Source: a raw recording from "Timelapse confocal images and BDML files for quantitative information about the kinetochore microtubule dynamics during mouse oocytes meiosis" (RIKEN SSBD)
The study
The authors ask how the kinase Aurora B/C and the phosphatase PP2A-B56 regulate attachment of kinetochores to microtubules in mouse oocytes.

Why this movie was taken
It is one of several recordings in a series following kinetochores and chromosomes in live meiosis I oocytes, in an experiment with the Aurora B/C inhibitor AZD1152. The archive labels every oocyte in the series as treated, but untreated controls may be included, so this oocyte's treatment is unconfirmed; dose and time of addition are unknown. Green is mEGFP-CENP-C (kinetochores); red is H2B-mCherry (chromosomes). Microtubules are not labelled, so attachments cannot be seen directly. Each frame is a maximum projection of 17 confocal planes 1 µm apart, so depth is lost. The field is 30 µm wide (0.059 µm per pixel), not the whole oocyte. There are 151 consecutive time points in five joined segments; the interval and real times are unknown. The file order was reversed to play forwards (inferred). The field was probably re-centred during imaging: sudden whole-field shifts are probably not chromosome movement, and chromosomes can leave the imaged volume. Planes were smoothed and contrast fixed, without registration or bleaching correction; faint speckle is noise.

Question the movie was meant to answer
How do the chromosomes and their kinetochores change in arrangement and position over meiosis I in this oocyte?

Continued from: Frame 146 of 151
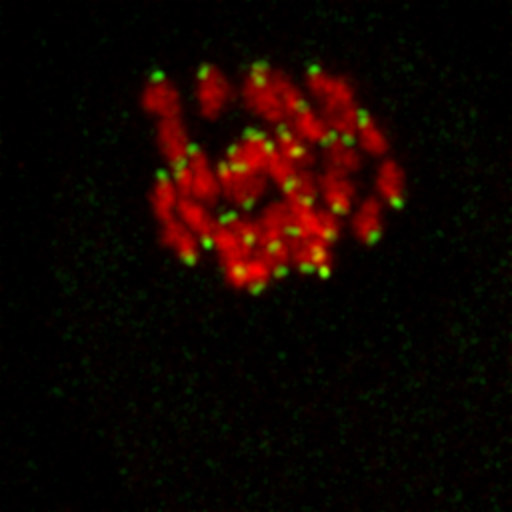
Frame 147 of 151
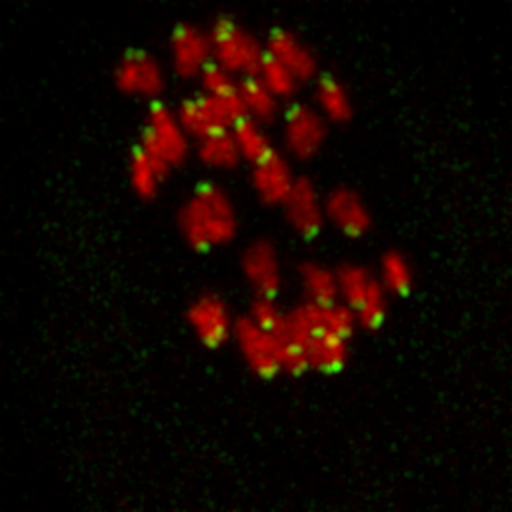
The oocyte is now well into anaphase I, and its homologues are being hauled toward opposite poles as two largely separate sets. In one frame the group's length along the spindle axis grows from about 13.5 to 21 µm, and the intermingled halves sort out. The homologues of the rightmost bivalent, if followed correctly, go from about 5 to 13 µm apart.

Almost every rod-like chromosome has CENP-C at its poleward end with its arms trailing, as expected for telocentric mouse chromosomes under kinetochore-microtubule pull. Some ends carry two close spots, probably sister kinetochores moving together to one pole. This orderly polarity suggests most bivalents were bioriented by onset, despite their misalignment.

Several chromosomes trail between the sets, probably because staggered bivalents gave their homologues different distances to cover. One rounded body has CENP-C at both ends, about 3.4 µm apart: an unseparated bivalent, opposed sister attachments, or two chromosomes overlapping in projection. Segregation accuracy cannot be judged yet, and treatment remains undetermined.

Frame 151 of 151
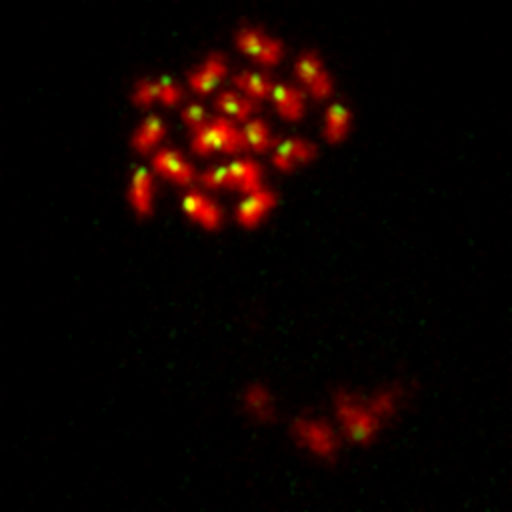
The oocyte completes the main separation of homologues in anaphase I, ending with two clearly parted chromosome sets. The body with CENP-C at both ends splits by frame 148; its kinetochores go from about 3.4 to 8 µm apart by frame 149, one half trailing each way. This makes it a late-parting bivalent, not opposed sister attachments. Whole-group length rises from about 21 to 25 µm by frame 149, then barely grows.

The near set turns from parallel rods with CENP-C leading into a rounded group of about 18–20 condensed bodies, several with central kinetochores. This is close to the 20 dyads expected. The far set dims and nearly loses CENP-C, so the spindle is probably tilting and carrying it out of the imaged volume. Its count, the final laggard's fate and segregation accuracy therefore stay unknown.

No nucleus visibly re-forms; mouse oocytes normally proceed directly to meiosis II. Polar-body extrusion is not visible. Unstable alignment clearly did not block anaphase, but treatment remains undetermined.

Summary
In meiosis I, kinetochores capture microtubules so that each bivalent's homologues are pulled toward opposite poles. Arm cohesin resists that pull until separase cleaves it. At frame 1 this oocyte's chromatin surrounded the probable nucleolus, with CENP-C in about ten spots. The shell collapsed between frames 8 and 11, and individual bivalents had resolved by frame 34, many with both kinetochores facing inward, probably around a microtubule ball. They jostled without a plate until about frame 66, when bivalents began stretching along a shared axis, implying a bipolar spindle. A fairly level but incomplete plate formed by frame 84, but bivalents then slid along the axis. From about frame 111 compact bivalents came loose, with partial regathering at frames 133–142. Anaphase began between frames 145 and 146 despite misalignment, and the sets largely parted by frame 147. By frame 151 the near set held about 18–20 bodies, close to the 20 dyads expected, while the far set had mostly left the imaged volume.

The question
The movie answers this clearly for the broad sequence and partly for the details. Kinetochores go from clusters (frame 1) to inward-facing pairs (34–64), to opposed, stretched pairs in a transient plate (74–84), then to staggered bivalents moving along the spindle axis (87–145), and finally to poleward-leading ends in two sets (146–151). Projection, overlap and ambiguous partners limit individual tracking, and the unknown interval prevents real speeds or durations. Attachment type is only inferred, and the far set's count and segregation accuracy remain unknown. 

Other oocytes of the series, also of unconfirmed treatment, help to place this one. In two of the same date (L9 and L10) no level plate forms and the homologues do not part cleanly, leaving joined chromatin masses; this begins after roughly 100 frames from shell collapse, against nearly 140 here, if intervals match. Another (120713_L5) resembles this oocyte: stretched, staggered bivalents, then two parted sets. Aurora inhibitors are known to cause misalignment and failed cytokinesis (PMC3937256) and to weaken the checkpoint (PMC3898714), so this oocyte looks closer to the mild group. That hints at an untreated or weakly affected oocyte, but without a confirmed control no drug effect can be concluded.

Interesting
1. The plate forms and then disperses, while many bivalents slide without changing length (frames 87–145). Opposing pulls may persist while the forces that centre chromosomes fail. The loss of order is fairly certain, the cause is not; 120713_L5 is also staggered for many frames but levels before anaphase, so this may be ordinary variation. Labelled microtubules, cold-stable attachment assays and confirmed controls, with PP2A-B56 depletion, would test it.

2. Compact outliers with CENP-C only 2–3 µm apart, which looked weakly or laterally attached, stretched in both directions at anaphase (frames 145–146). At least some were probably bioriented under low tension, or became so just beforehand; moderate confidence. Faster 3D imaging with labelled microtubules would separate these, and imaging Mad2 and securin would show whether the checkpoint had been satisfied.

3. One bivalent kept CENP-C at both ends at frame 147 and split by frame 148, after most homologues had parted. It may have had residual cohesin or tangled DNA, or simply a late start; low confidence. A separase sensor, Rec8 imaging, topoisomerase II perturbation and chromosome counts in the resulting eggs would help.

